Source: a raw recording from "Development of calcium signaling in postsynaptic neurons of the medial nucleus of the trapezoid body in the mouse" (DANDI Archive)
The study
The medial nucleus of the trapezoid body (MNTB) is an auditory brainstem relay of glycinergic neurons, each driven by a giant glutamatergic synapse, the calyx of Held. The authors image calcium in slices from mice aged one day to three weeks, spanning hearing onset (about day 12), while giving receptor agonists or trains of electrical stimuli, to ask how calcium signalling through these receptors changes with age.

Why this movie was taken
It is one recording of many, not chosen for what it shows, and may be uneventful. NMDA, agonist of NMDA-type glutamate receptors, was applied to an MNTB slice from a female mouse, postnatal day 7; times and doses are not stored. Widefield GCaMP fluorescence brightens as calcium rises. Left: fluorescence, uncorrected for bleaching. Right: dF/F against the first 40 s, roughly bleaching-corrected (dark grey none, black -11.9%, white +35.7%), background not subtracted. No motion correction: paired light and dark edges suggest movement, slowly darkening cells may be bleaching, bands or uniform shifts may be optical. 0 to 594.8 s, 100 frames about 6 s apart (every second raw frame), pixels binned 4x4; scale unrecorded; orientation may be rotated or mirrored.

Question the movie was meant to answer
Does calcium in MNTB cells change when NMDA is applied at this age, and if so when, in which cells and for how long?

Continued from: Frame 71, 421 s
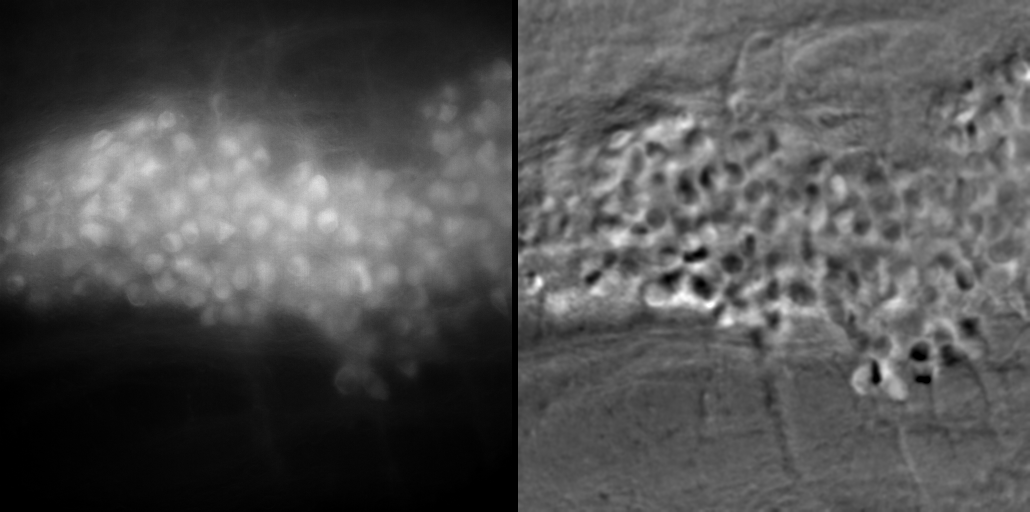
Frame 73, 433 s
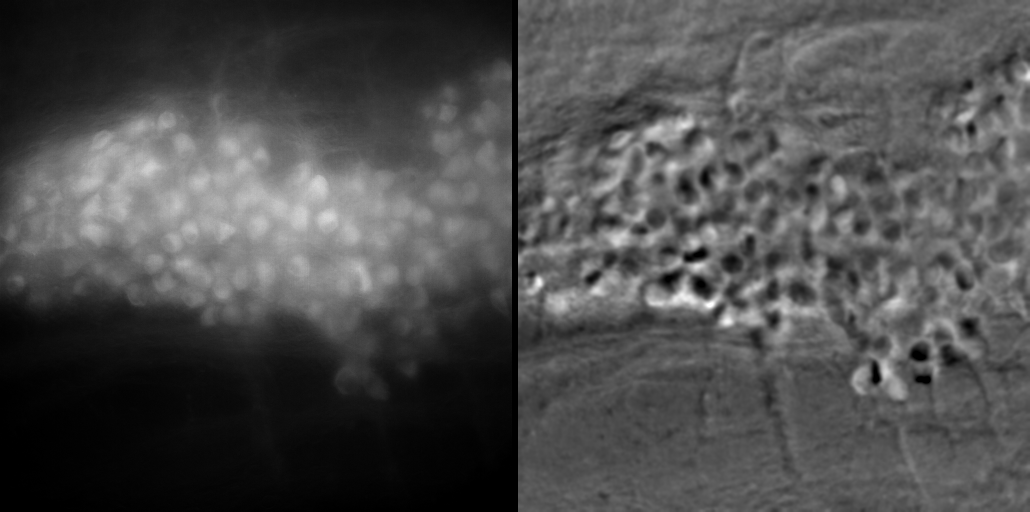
The MNTB neurons continue to lose calcium signal quickly: the nuclear average drops from about 9% to 7% above baseline in 12 s, passing below half of its plateau, while the cell-poor tissue on either side loses under 1 point. Clearance is clearly ahead of entry across the nucleus, as expected if NMDA is leaving the tissue and its receptors are closing.

Neighbours still differ. In the interior, one oval soma and a couple of cells just below it stay raised across much of their area, while somata beside them are at or below their starting level. The oval soma was blurred before the response and is now sharply outlined, so it probably looks raised because it has come into focus, not because it carries more receptors or clears calcium poorly. It is fading along with its surroundings. The mosaic is therefore a record of the slice's shift in depth and position, laid over a shared recovery.

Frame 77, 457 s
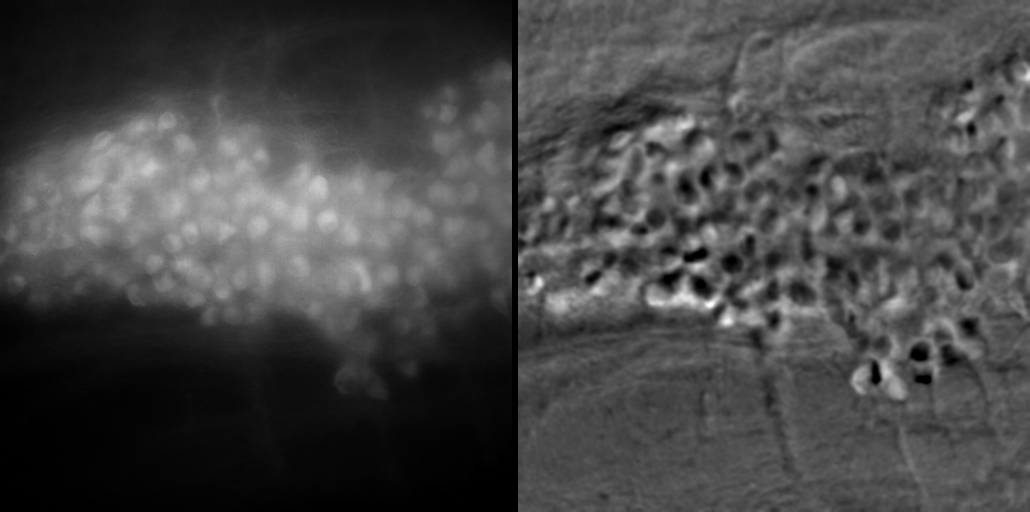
The MNTB neurons are still recovering: the nuclear average falls from about 7% to 4% above baseline over these 24 s. The cell-poor tissue on either side also loses 1–2 points, so part of the step may be optical or scattered light from the dimming nucleus, but the fall inside is about twice as large and continues the same steady course. Closing NMDA receptors and continued extrusion by pumps and exchangers would explain it.

The raised oval soma fades by about 3 points, the same as the tissue around it. It is therefore unloading at the common rate from a higher apparent level, and there is no sign that its pumps or mitochondria are overwhelmed. Its fixed offset fits its having come into focus since the baseline. The dark somata keep their soft outlines because they have left the focal plane; whether they also swelled cannot be told.

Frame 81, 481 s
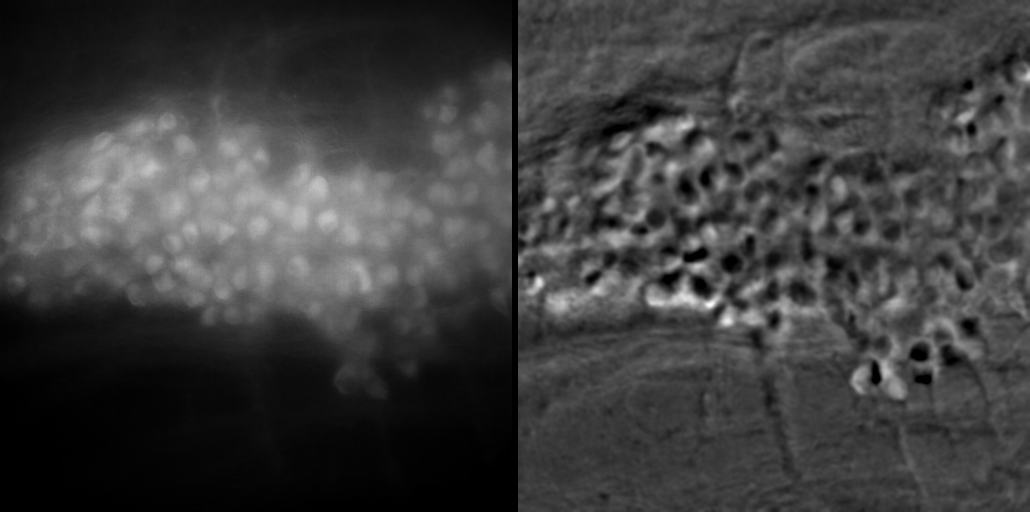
The MNTB neurons approach their starting level more slowly: the nuclear average falls from about 4% to 2% above baseline by 481 s, stepping down at each sample. The cell-poor tissue above and below drops by about 4 points at the same time, but that is the usual flicker of dim tissue, which had little effect on the packed nucleus earlier. The steady decline inside therefore still looks like calcium clearance tailing off as little NMDA-driven entry remains, although bleaching beyond the rough correction could contribute.

The contrast between neighbours is unchanged: the raised oval soma stays above the dark cells around it, but it dims in step with them, and the lower-margin pair dims slightly as well. If the mosaic came from neurons unloading at different rates, the raised cells should converge on their neighbours. Parallel fading instead fits one shared recovery seen through a lasting change in focus and position.

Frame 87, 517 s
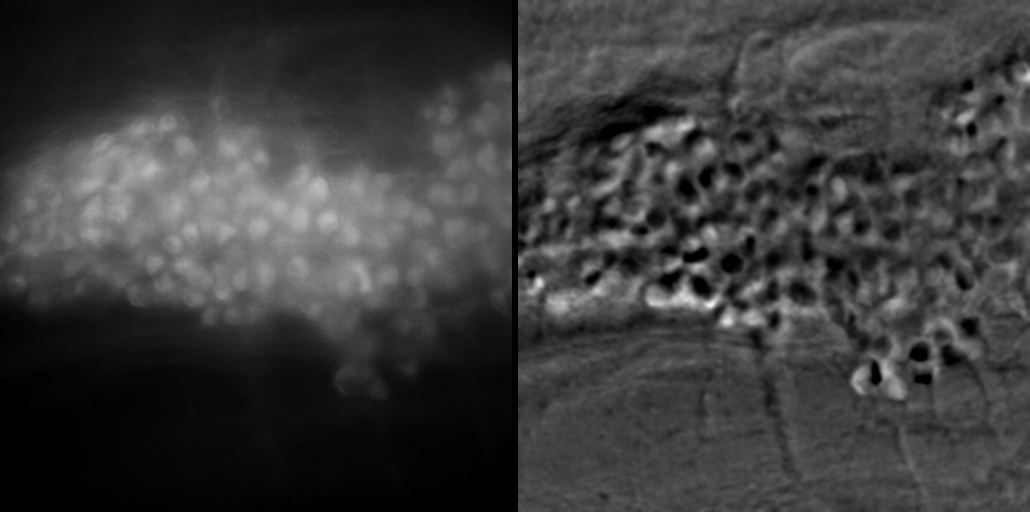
The MNTB neurons reach about their starting level over these 36 s: the nuclear average goes from 2% above baseline to zero by about 505 s and stays there at 517 s, while the cell-poor tissue on either side brightens slightly. No cell starts a second rise. This fits NMDA-driven entry having ended and clearance being nearly complete. The match to zero is not proof, because the bleaching correction is set from the end of the recording and the cells in focus are no longer quite the same ones.

The nucleus at the end opposite the outlying cluster has a dark strip beyond its upper edge and a bright one along its lower edge. This pairing shows the tissue sliding toward the lower side, and the drift is still going on, so the strips are not evidence of swelling or of lasting calcium differences. Swelling of individual neurons remains possible, but the mosaic of bright and dark somata is mostly mechanical.

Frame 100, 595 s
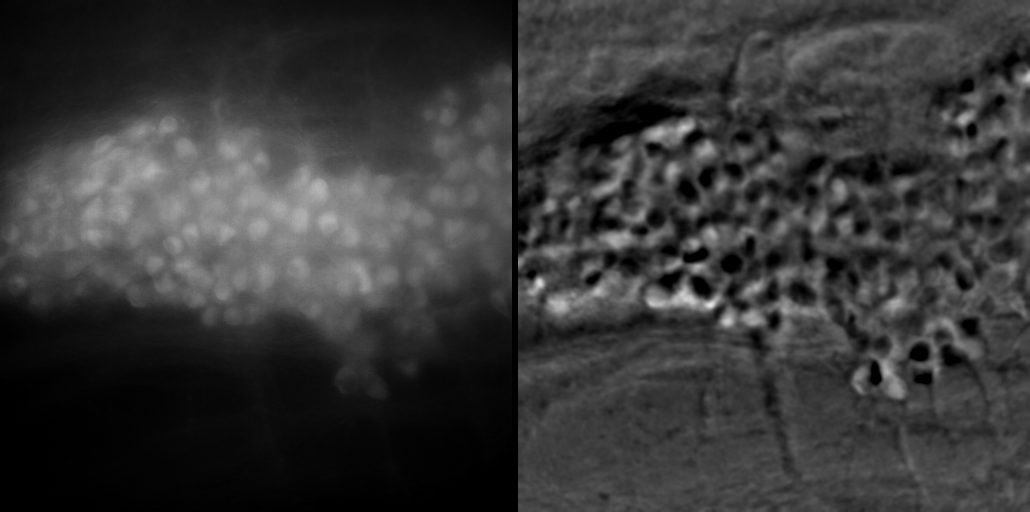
The MNTB neurons end the recording near their starting level, with no second calcium rise over these 78 s. The nuclear average slips by only about 1 point, within what slow drift or bleaching could cause, so the quick recovery phase is over. Uncorrected fluorescence also ends at or slightly below the level projected from the slow fade before the response, which supports a largely complete return without relying on the correction. Movement and refocusing keep the exact final calcium level uncertain.

Dark and raised somata keep their places because the slice has moved and is still creeping. One neuron of the lower-margin pair dims clearly during this interval, and the other only slightly. No cell flashes alone, so ongoing bursts are not evident at this sampling.

These P7 neurons therefore very probably respond to NMDA as a population: a staggered rise from about 162–168 s, a plateau at about 204–264 s, a slow decline, a faster recovery from about 400 s and a return near baseline by about 505 s. At half height the response lasts about four minutes.

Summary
Each MNTB principal neuron balances calcium entry, through NMDA receptors and the voltage-gated channels that depolarization opens, against pumps, exchangers and mitochondria. GCaMP reports the net cytosolic result. Until about 156 s the neurons showed no convincing response, while the slice shifted from 36 s and began to deform at the lower margin from about 100 s. Calcium then rose from 162–168 s in groups at the edges of the nucleus and swept inward, with scatter between neighbours. Half of the somatic sites reached half of their rise between 178 and 188 s, and the last by about 190 s. From about 204 to 264 s the nucleus held a plateau about 17–18% above baseline. It fell slowly to about 12% by 397 s, then about three times faster, reaching half of the plateau at about 427 s and the starting level by about 505 s. The late fall probably reflects NMDA washing out while clearance continued. Throughout, the slice kept drifting sideways and in depth, so some somata blurred while others became sharp. The late mosaic of dark and raised cells is mostly this movement laid over a shared recovery.

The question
The movie answers much of this. Calcium very probably rises in P7 MNTB neurons, starting at 162–168 s at the edges and reaching the middle by 186–198 s. All 126 somatic sites measured brightened by more than 5%, although haze shared between neighbours prevents a true count of responding cells. The rise lasts about four minutes at half height and returns near its starting level by about 505 s. That return is probable but not exact, because the bleaching correction is anchored to the end of the recording and the focal plane moved. A second NMDA recording from the same animal also rose and came back close to its starting level by about 480–500 s, whereas in an AMPA recording from that animal the nuclear average changed by no more than about 2.5%. That comparison argues against a mere handling artefact, but without the application time, a vehicle control or an antagonist, neither delay nor NMDA-receptor dependence can be established.

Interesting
1. Edge neurons responded before interior ones, and close neighbours differed in timing (168–190 s). Dim tissue above the nucleus rose at least as early. Agonist access, receptor number or magnesium block could explain this. I am fairly sure of the order, but not of the cause. Local NMDA puffs, with and without magnesium, during motion-corrected two-photon imaging would test it.

2. Recovery had two phases, slow until about 400 s and then faster. A change from persisting NMDA to washout would explain the bend, as would clearance speeding up once mitochondria stop releasing stored calcium. I am confident of the bend, less so of washout. Logged perfusion times and a mitochondrial uptake blocker would separate these.

3. Somata changed focus in both directions, and a few very bright lower-side cells faded as neighbours sharpened, so they probably left focus rather than lysed. The slice began moving before the calcium rise, and an AMPA recording with little calcium response drifted and blurred too, so NMDA-driven swelling is not needed to explain this, though it could add to it. Z-stacks and a calcium-insensitive volume marker would test for swelling.

